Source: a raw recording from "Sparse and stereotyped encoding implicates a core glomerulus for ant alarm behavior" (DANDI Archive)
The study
The authors image the antennal lobe, the brain's first smell centre, in living clonal raider ants (Ooceraea biroi) while one odour is given, to ask how alarm pheromones are represented across glomeruli and how alike this is between individuals.

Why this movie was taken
It is one of many recordings with alarm pheromones, general odorants or control; this one is a negative control, paraffin oil alone, given from 2.3 to 7.3 s. The worker is 92-99 days into adulthood (clonal line B; ie1-DsRed, ObirOrco-QF2, 15xQUAS-GCaMP6s). Olfactory sensory neuron axons carry GCaMP6s, brighter when calcium rises. Right antennal lobe, two-photon; up is lateral, right is anterior, though the picture may be rotated or mirrored. Left panel: fluorescence, dim planes brightened. Right panel: largest rise over the first two volumes, black 0% or less, white +150%; falls are not shown. Each frame projects 8 of 33 planes (35-140 µm deep, 15 µm apart), so depth is lost. 40 frames, about 1.2 s apart, 0 to 47.18 s; 0.385 µm per pixel. Sideways shifts were cancelled, but not bleaching or depth drift; movement can cause speckle, patches or bright edges at right.

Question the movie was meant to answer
Does fluorescence in the antennal lobe change when paraffin oil alone is given, and if so where and when?

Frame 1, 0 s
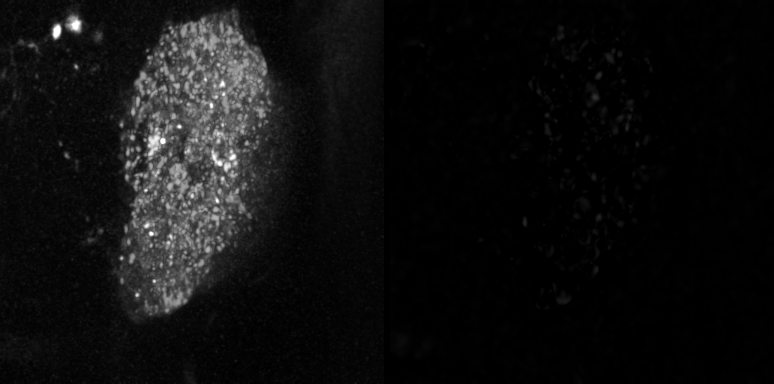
The antennal lobe is at rest before any stimulus, its olfactory sensory neuron axons holding a steady baseline of calcium. These neurons have their cell bodies in the antenna, where odorant receptors paired with the co-receptor Orco open cation channels when an odour binds. Spikes then travel to the lobe, and calcium enters the axon terminals and drives transmitter release. In insects generally, axons sharing a receptor converge on one glomerulus, so an odour's identity becomes a spatial pattern; clonal raider ants have around 500 glomeruli. Local interneurons and projection neurons, unlabelled here, process and relay that pattern.

GCaMP6s fills a packed, elongated neuropil whose grainy texture comes from axon terminals, with individual glomeruli overlapping in the projection. Its uneven brightness may reflect differing axon density, expression or resting calcium, so bright spots need not be active. The bright bodies and thin process outside the lobe are probably other GCaMP-expressing cells.

The change map shows only faint scattered flecks, as expected from noise or slight movement, and this volume is itself part of the baseline. Paraffin oil will test whether solvent vapour or the delivery itself excites these axons, against which true odour responses must be judged.

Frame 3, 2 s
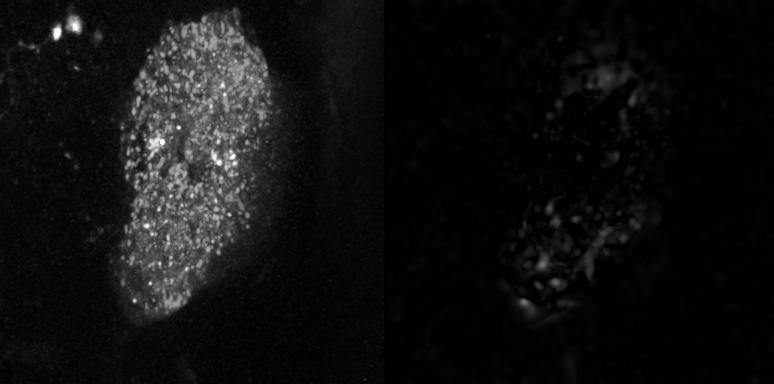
The lobe probably shifted slightly in depth here, rather than its olfactory sensory neurons starting to fire. In this first volume outside the baseline, weak rises appear toward the medial end, with a fainter patch toward the lateral end. They form smears and rims that cross glomerular borders and spill past the neuropil edge. Meanwhile several bright spots in the GCaMP6s image fade or change, as when different axon terminals enter the imaged planes. A receptor-specific response should instead fill discrete glomeruli, because axons sharing a receptor converge there.

By frame count this volume is at about 2.4 s, just as paraffin oil delivery begins. The timing is therefore ambiguous: the ant may have moved its muscles, spontaneously or when touched by the airflow, and displaced the brain. A small solvent or mechanosensory response cannot be excluded. If axons are responding, the same glomeruli should stay bright through delivery; a displacement should revert or wander.

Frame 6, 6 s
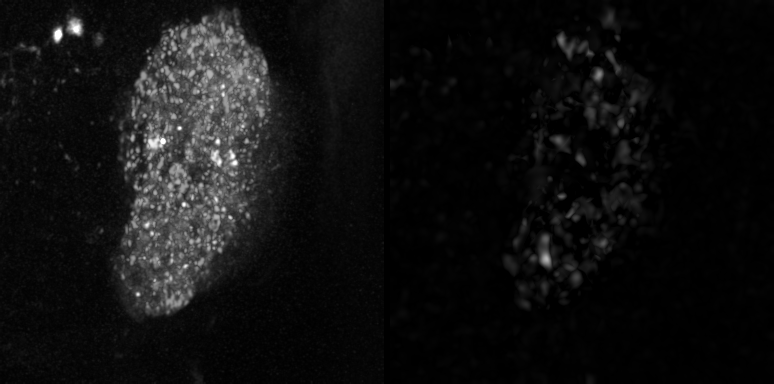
Paraffin oil has not driven any clear, coherent activation of the olfactory sensory neuron axons, although delivery is well under way. The lateral patch and medial rim seen at 2 s disappeared by the next volume, supporting brief displacement there. By 6 s, weak, irregular rises are scattered along the whole lobe and reach the thin process outside it, while individual bright GCaMP6s spots swap without overall brightening. Continued small shifts in depth probably explain most of this.

One compact spot in the medial third is less easily dismissed. It emerges by 2.4 s and holds at about +85 to +100% from 4 to 6 s. A broader patch on the anterior side also recurs, but is weaker and more broken up by 6 s. The spot could be calcium entering one glomerulus's terminals, from a weak solvent response or spontaneous firing. My earlier test was too strict, since a lasting displacement would also hold a spot bright. Nor need a response fall at 7.3 s: in this ant's alarm-pheromone recordings, evoked rises become clear at about 4 to 7 s and outlast the odour by many seconds.

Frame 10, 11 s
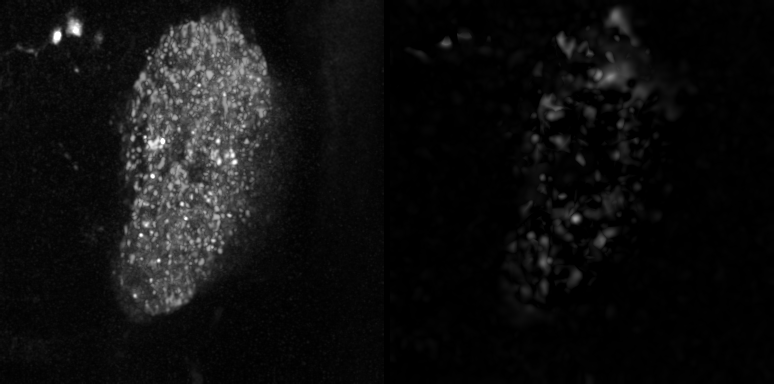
The olfactory sensory neuron axons still show no clear response to paraffin oil, and the end of delivery at 7.3 s brings no coordinated fall in calcium. The compact medial spot eases from about +100% at 6 s to +70 to 80% at 7 to 10 s, and the weak anterior patch strengthens slightly over the same time. That does not exclude a small solvent response in the spot, because odour-evoked rises in this ant also outlast delivery.

Between 10 and 11 s the lobe has probably shifted in depth again. At 10 s the bright bodies outside it slip about 0.8 µm medially relative to the neuropil, and they and the thin process rise on the map. At 11 s these rises continue, and a hazy one appears at the anterior side of the lateral end and spills beyond the neuropil. Many GCaMP6s spots in the lobe change at the same moment. A displacement explains this better than late firing confined to particular glomeruli. In this same volume the medial spot drops to about +50%, while a rounder one, about 20 µm away toward the lobe's middle, strengthens to about +85%. Such an exchange suits terminals moving in and out of the imaged planes, so the fading cannot be read simply as response decay.

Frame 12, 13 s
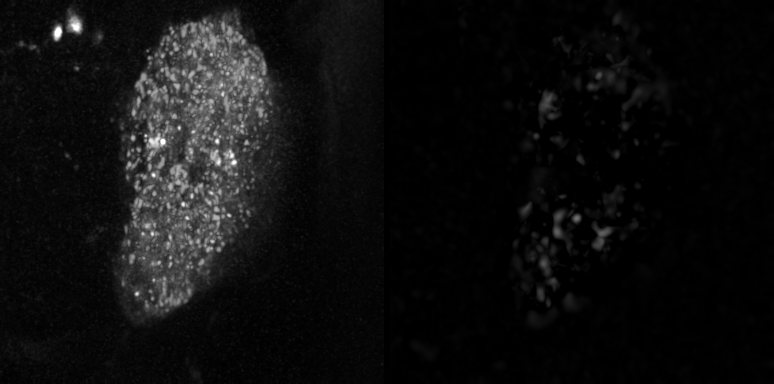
The olfactory sensory neuron axons remain without a coherent response nearly 6 s after paraffin oil delivery ended. The hazy rise at the lateral end largely collapses by 12 s, and the rise in the outside process disappears in that same volume. Such a brief, joint change in two separate structures supports the displacement suggested at 11 s. GCaMP6s usually releases calcium over about a second or more, so real firing would probably have left more of a tail.

By 13 s the lateral half is quieter, but irregular patches strengthen around the rounder medial spot, which stays at about +60 to 70%, while many GCaMP6s spots again change shape or swap. Probably the lobe has settled at another depth, exposing different terminals. The medial spot seen during delivery does not recover, remaining near half its 6 s height at 12 and 13 s. A small solvent response could decay this way. However, the loss came mainly in the one volume when the lobe shifted and the rounder spot brightened, so a change of depth fits at least as well.

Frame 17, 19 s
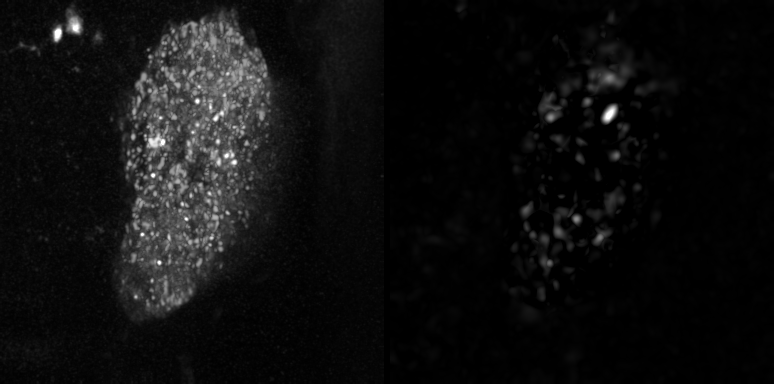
The olfactory sensory neurons still show no lobe-wide response to paraffin oil, but by 19 s calcium has probably risen in a few axon terminals of the lateral third. A compact, sharply bounded patch, about 7 by 3.5 µm, appears there on the anterior side between 18 and 19 s and jumps within one volume to about +150%, the strongest rise so far. Two adjoining bright GCaMP6s spots appear at the matching place while many terminals around them keep their pattern. Its small, discrete shape fits part of one glomerulus, so spontaneous firing is possible. Starting about 12 s after delivery ended, it is unlikely to be a solvent response.

Displacement remains an alternative: an elongated rise on the posterior margin is bright only at 18 s, while weak lateral rises spread from 15 to 16 s and the medial ones thin by 19 s, with other GCaMP6s spots swapping. The rounder medial spot persists throughout. The medial spot seen during delivery brightens again at 18 s, to about +85%, and dims by 19 s, so it can rise without the stimulus. A gradual fade of the new patch would favour calcium; abrupt loss, displacement.

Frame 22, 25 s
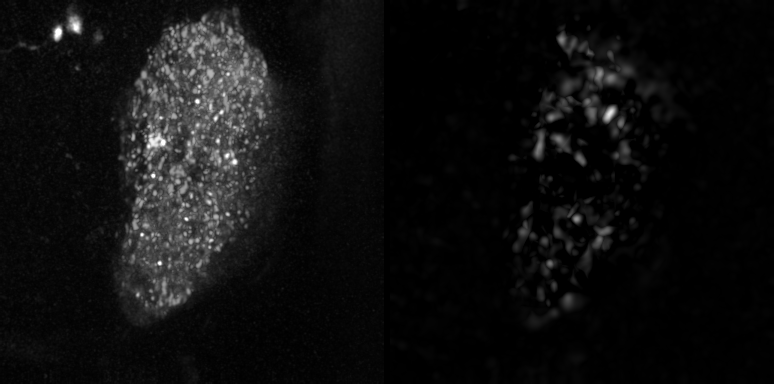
The axon terminals in the lateral third probably hold less calcium now than at 19 s, although the lobe as a whole shows no delayed response to paraffin oil. The compact patch stays strong at 21 s, then weakens unevenly but remains distinct at 25 s, and the matching GCaMP6s spots also dim. By my earlier test, this favours spontaneous firing in part or all of one glomerulus. So slow a fade would probably need continued, declining activity, since GCaMP6s alone should recover faster; gradual depth drift also remains possible.

Around it, the lobe is probably still moving. The elongated rise on the posterior margin returns at 22 and 23 s, weakens at 24 s and returns at 25 s, while the lateral haze weakens at 22 and 23 s, then recovers. At 25 s new rises border the medial tip and the outside process looks more continuous, resembling the 11 s displacement. The medial spot persists, still unrelated to the stimulus.

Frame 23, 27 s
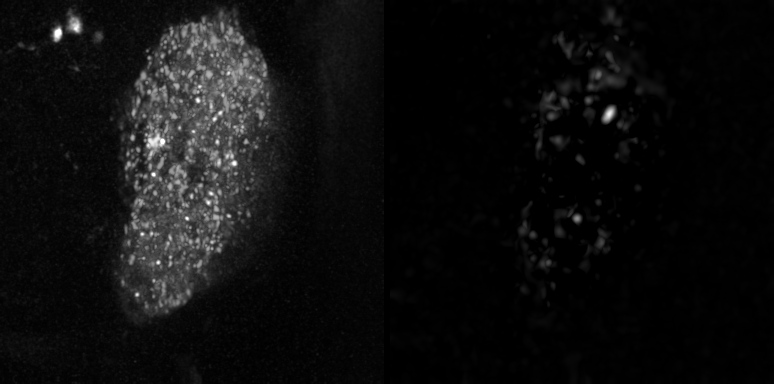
The lobe has probably moved back toward its baseline depth, while calcium is probably still raised in a few olfactory sensory neuron terminals of the lateral third. Between 25 and 27 s the scattered rises weaken together along the lobe: the elongated one on the posterior margin shrinks to a thin trace, and those at the medial tip nearly vanish. Such a joint loss in separate places fits displacement relaxing better than many axons falling silent at once.

The compact lateral patch does not follow, holding at about +130% with the same outline. It has lost little more than a tenth of its 19 s height in 7 s. This independence favours calcium that is declining slowly in part of one glomerulus, though local tissue deformation remains possible. Such persistence is not strange for these axons, since odour-evoked rises in this ant can take 10 s or more to halve. The medial spot also persists, with little change. Almost 20 s after paraffin oil ended, neither suggests a solvent response.

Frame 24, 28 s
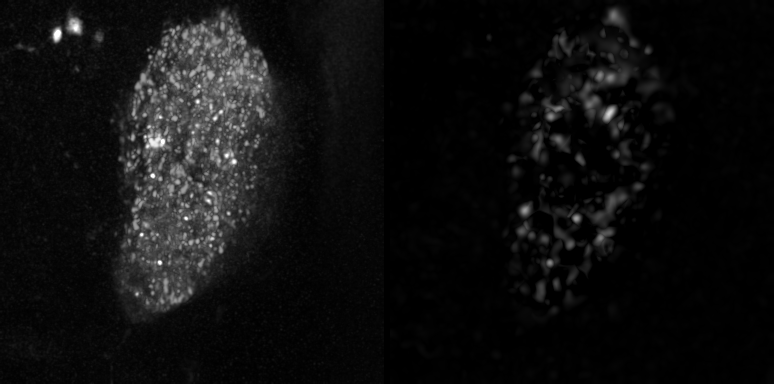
The lobe has probably been displaced again, so the return toward baseline depth I inferred at 27 s was only brief. Within one volume, weak rises spread along almost its whole length, including both margins and the medial end, and a hazy one strengthens at the extreme lateral tip. Many are smears or thin rims around dark centres, and GCaMP6s spots swap throughout the lobe without overall brightening. Olfactory sensory neurons firing together should instead fill whole glomeruli. Coming about 21 s after paraffin oil ended, this is also too late for a plausible solvent response.

The compact lateral patch stays in place but narrows and dims slightly while its surroundings rise. Continuing spontaneous calcium in part of one glomerulus still fits, but movement could have trimmed it, so the dimming need not mean less firing. The medial spot barely changes. A new compact rise on the posterior margin of the medial half could be activity, but its appearance amid this shift makes displacement likelier.

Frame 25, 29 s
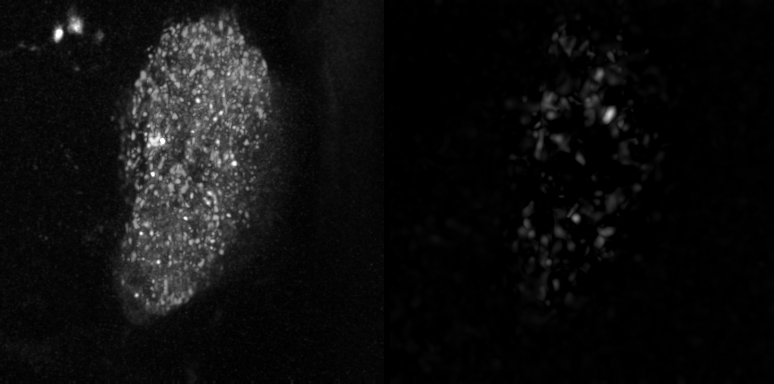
The lobe has probably relaxed most of the way back from its 28 s displacement, with still no sign of the olfactory sensory neurons firing as a population. Within one volume the haze at the extreme lateral tip vanishes, and weak rises along both margins and at the medial end fade together. The new compact rise on the posterior margin nearly disappears with them, so it was more likely displacement than activity.

The compact lateral patch stays in the same place at about +115%, barely below its 28 s level. It neither brightened when most of the lobe rose at 28 s nor fell back with it now, which strengthens the argument that it behaves independently. Slowly declining calcium in a few terminals of one glomerulus therefore fits better than terminals held at a new depth, although the latter is not excluded. The medial spot persists with little change, still unrelated to paraffin oil, which ended about 22 s ago.

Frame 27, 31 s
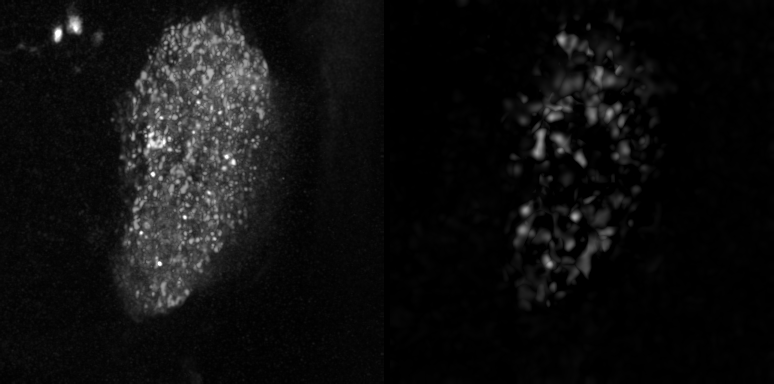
The lobe has probably been displaced again, more strongly than at 28 s, and the olfactory sensory neurons still give no sign of a delayed response to paraffin oil. Weak rises strengthen first in the medial third at 30 s, then by 31 s cover almost the whole lobe. They form irregular pieces and rims around dark gaps, with haze in the lateral part, while GCaMP6s spots swap throughout and the lobe does not brighten overall. The elongated rise on the posterior margin also broadens and brightens, as in earlier shifts.

The compact lateral patch continues to fade, from about +115% at 29 s to +93% at 30 s and +83% at 31 s. It now stands no brighter than its neighbours, largely because they have risen around it. By my 19 s test, a decline spread over about 12 s after an abrupt start favours a fading calcium rise in a few terminals of one glomerulus. The last steps are faster and coincide with movement, so part of that loss may be displacement. The medial spot persists, still unrelated to the stimulus.

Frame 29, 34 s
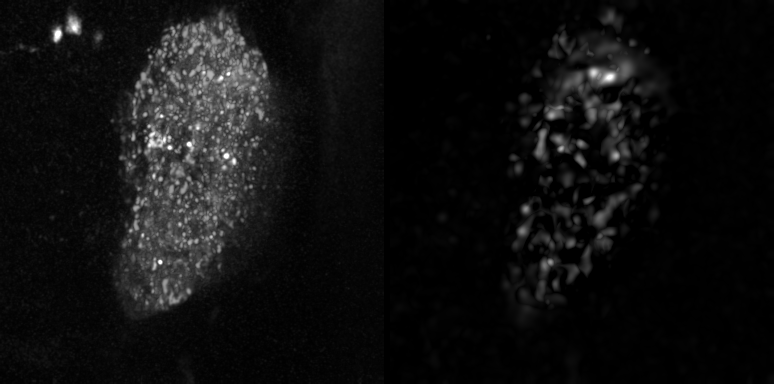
The lobe is probably still displaced and has shifted further in its lateral third, though a few olfactory sensory neuron terminals there may also have gained calcium. Between 33 and 34 s, two compact, adjoining rises become the strongest signal in the lobe, and bright GCaMP6s spots appear at the matching place. They lie about 14 µm lateral of the fading compact patch, so they are not its return. The same places rose more weakly during earlier shifts. A glomerulus firing spontaneously could produce these cores. However, they sit in a hazy arc that spills past the anterior edge of the neuropil, much as at 11 s, and faint rises now lie beyond both ends of the lobe. Axon firing would not explain signal outside the neuropil, so displacement remains likelier.

The rest of the lobe stays patchy without brightening together, while the older lateral patch has sunk to about +55 to 70%. The elongated rise on the posterior margin peaks at 33 s and then weakens, and the medial spot dims but persists. Beginning over 25 s after paraffin oil ended, the lateral rise is very unlikely to be a solvent response.

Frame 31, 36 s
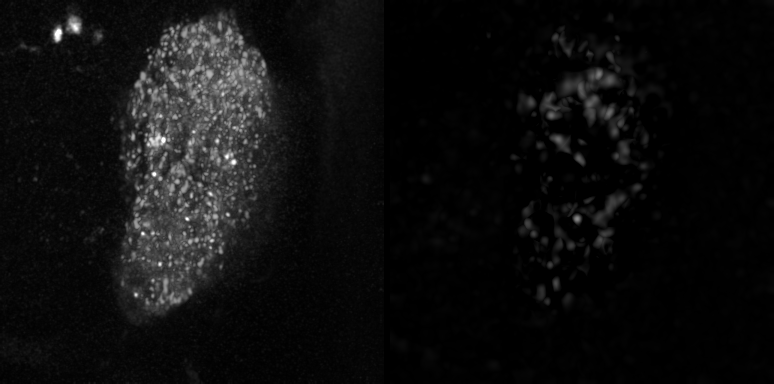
The lobe has probably moved again, then settled part of the way back toward its baseline depth, with no coordinated firing of the olfactory sensory neurons. At 35 s the bright bodies outside the lobe slip about 1 µm medially relative to the neuropil and show narrow, edge-like rises. Both changes reverse by 36 s, a sign of tissue shifting rather than calcium entering those cells. In the same two volumes the elongated rise on the posterior margin brightens and then disappears, and rises thin along most of the lobe.

The two compact lateral rises of 34 s fade sharply by 35 s, along with the haze around them, leaving only weaker patches at 36 s. This shared loss favours displacement, though a brief burst in one glomerulus is not excluded. The medial spot first seen during delivery returns to about +100% at 35 s, then almost vanishes at 36 s. The rounder one nearer the lobe's middle does the opposite, recovering at 36 s after dimming at 34 and 35 s. This exchange resembles that at 11 s, so both spots probably depend at least partly on which terminals lie in the imaged planes. Neither follows paraffin oil, which ended almost 30 s ago.

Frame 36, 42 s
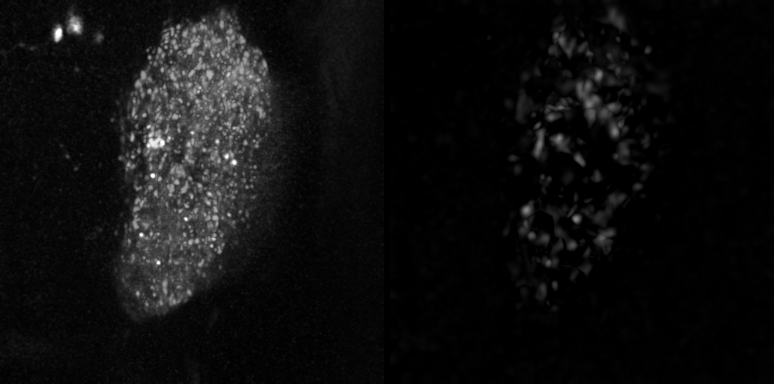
The lobe has probably moved through a similar displacement twice. At 38 s two adjoining compact rises return in the lateral third, set in haze that spills past the anterior edge of the neuropil, much as at 34 s. They weaken by 39 s and are largely gone at 40 s. Repeated firing of one glomerulus could explain the cores, but not the signal outside the neuropil.

The whole lobe is quieter at 40 and 41 s, probably nearer its baseline depth. At 42 s patchy rises return together along its length and beyond the lateral tip, again resembling displacement rather than firing of the olfactory sensory neuron population.

The rounder medial spot, which recovered at 36 s, persists throughout, dimming clearly only at 40 s. It has been present through most of the recording since 11 s, including volumes when the lobe was otherwise quiet. Spontaneous calcium in a few terminals or a lasting depth offset could hold it. Some 35 s after paraffin oil ended, it is not a plausible solvent response.

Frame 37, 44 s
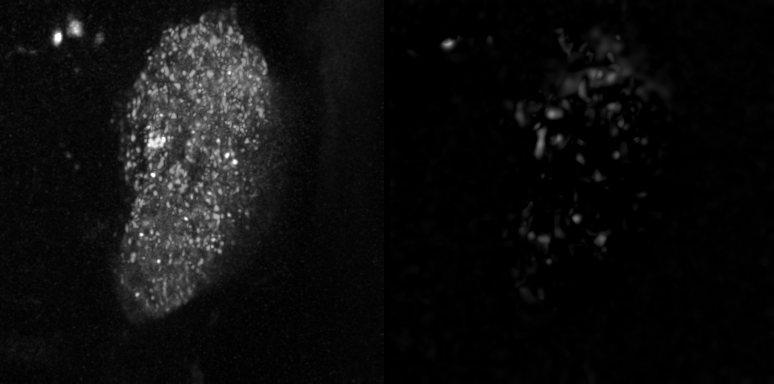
The lobe has probably moved from one displaced position to another within a single volume, and its olfactory sensory neurons still show no coordinated firing. The patchy rises of 42 s thin together along most of the neuropil. At the same time a hazy arc forms across the lateral end and spills past its anterior edge, much as at 34 and 38 s. One bright body outside the lobe gains a crescent-shaped rise along its medial edge, as at 35 s, while the bodies slip a little over 1 µm medially relative to the neuropil. Calcium entering that cell should fill it, so a shifted edge explains the crescent better.

The elongated rise toward the posterior margin stays, and a compact one beside it becomes brighter and rounder. Spontaneous calcium in a few terminals could produce this, but one volume during movement cannot show it. The rounder medial spot also persists, slightly dimmer. More than 36 s after paraffin oil ended, none of these looks like a solvent response.

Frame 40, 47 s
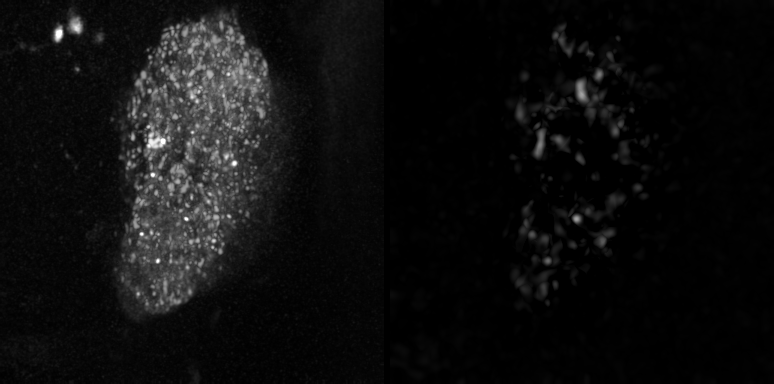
The lobe has probably kept moving to the end of the recording, with no coordinated firing of the olfactory sensory neurons. The crescent on the outside cell body is gone by 45 s, and the lateral haze weakens, then largely clears by 46 s. Medial rises and the elongated posterior one strengthen or hold at 45 s, thin together at 46 s and return together at 47 s. That shared reversal fits displacement back and forth.

The compact rise beside the elongated one fades over 45 to 47 s; brief calcium entry is possible, but movement could explain it. A bar-shaped rise in the lateral third, weak at 46 s, is among the strongest at 47 s, too late to test. The rounder medial spot persists throughout, so spontaneous calcium or a lasting depth offset remains possible.

Overall, paraffin oil evoked no clear, stimulus-locked response in these planes, though a small one could be hidden by movement. Mean GCaMP6s fluorescence in the lobe sank gradually by about 15%, without a rise during delivery, which suits bleaching or slow drift.

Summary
Olfactory sensory neurons in the antenna send axons into antennal lobe glomeruli, where spikes let calcium into the terminals and release transmitter. GCaMP6s in these axons reports that calcium. At 0 s the lobe was at baseline. Paraffin oil, given from 2.3 to 7.3 s, brought only weak, irregular rises and one compact medial spot, with no coherent activation of glomeruli and no coordinated fall at offset. Mean lobe fluorescence sank gradually by about 15%, without a rise during delivery. Scattered rises then waxed and waned, notably at 11, 25, 28, 31–35, 38, 42 and 44 s. They often formed rims or haze, spilled beyond the neuropil and changed together, while bodies outside the lobe at times slipped about 1 µm against it, so the lobe was probably shifting in depth. One event differed. A compact lateral patch jumped to about +150% within one volume at 19 s, kept its place through several shifts, and faded to about half by 31–33 s. This is probably calcium in a few terminals. Two rises about 14 µm farther lateral, at 34 and 38 s, sat in haze and followed movement.

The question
Partly answered. Fluorescence changed locally in the lobe, but I saw no clear change locked to paraffin oil. In this same ant, alarm pheromones drove discrete glomeruli strongly, starting at about 4 to 7 s and outlasting the odour by many seconds; paraffin oil produced nothing comparable in that window. The nearest candidate is the compact medial spot, which rose from 2.4 s to about +100% at 6 s and halved by 11 s. It rose again at 18 and 31–35 s without any stimulus, so depth shifts may explain it, but a small response in it cannot be excluded. The patch at 19 s began about 12 s after offset, too late for a likely solvent response. A strong, widespread response is therefore unlikely in these planes. A small one in a few glomeruli could be hidden by movement, by the projection or in unseen planes. Suppression cannot be judged, because the map omits falls.

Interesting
1. The lobe repeatedly shifts and partly returns. Muscle contraction, gut movement or haemolymph pumping could displace the brain. I am fairly confident of movement, not of its cause. Filming the ant while imaging a calcium-insensitive structural marker would test this.

2. The 19 s patch starts abruptly and fades slowly, like odour-evoked rises in this ant, so spontaneous firing in axons of one receptor type is plausible. In Drosophila, resting firing differs between receptor types (PMC11241008). Confidence is moderate, because one event in a projection cannot fully exclude a depth change. The two medial spots are less certain, since at 11 and 36 s one dimmed as the other brightened, as shifting planes would produce. Tracking each glomerulus in three dimensions, with and without silencing the antennal nerve, would separate these.

3. Bright bodies and a thin process lie outside the lobe. Antennal olfactory neurons have their somata in the antenna, so these could be other central cells expressing GCaMP6s, through true Orco expression or leaky QUAS. I am moderately confident they are cells. Orco in situ hybridisation, neuronal and glial staining, and QUAS-only ants would test this.

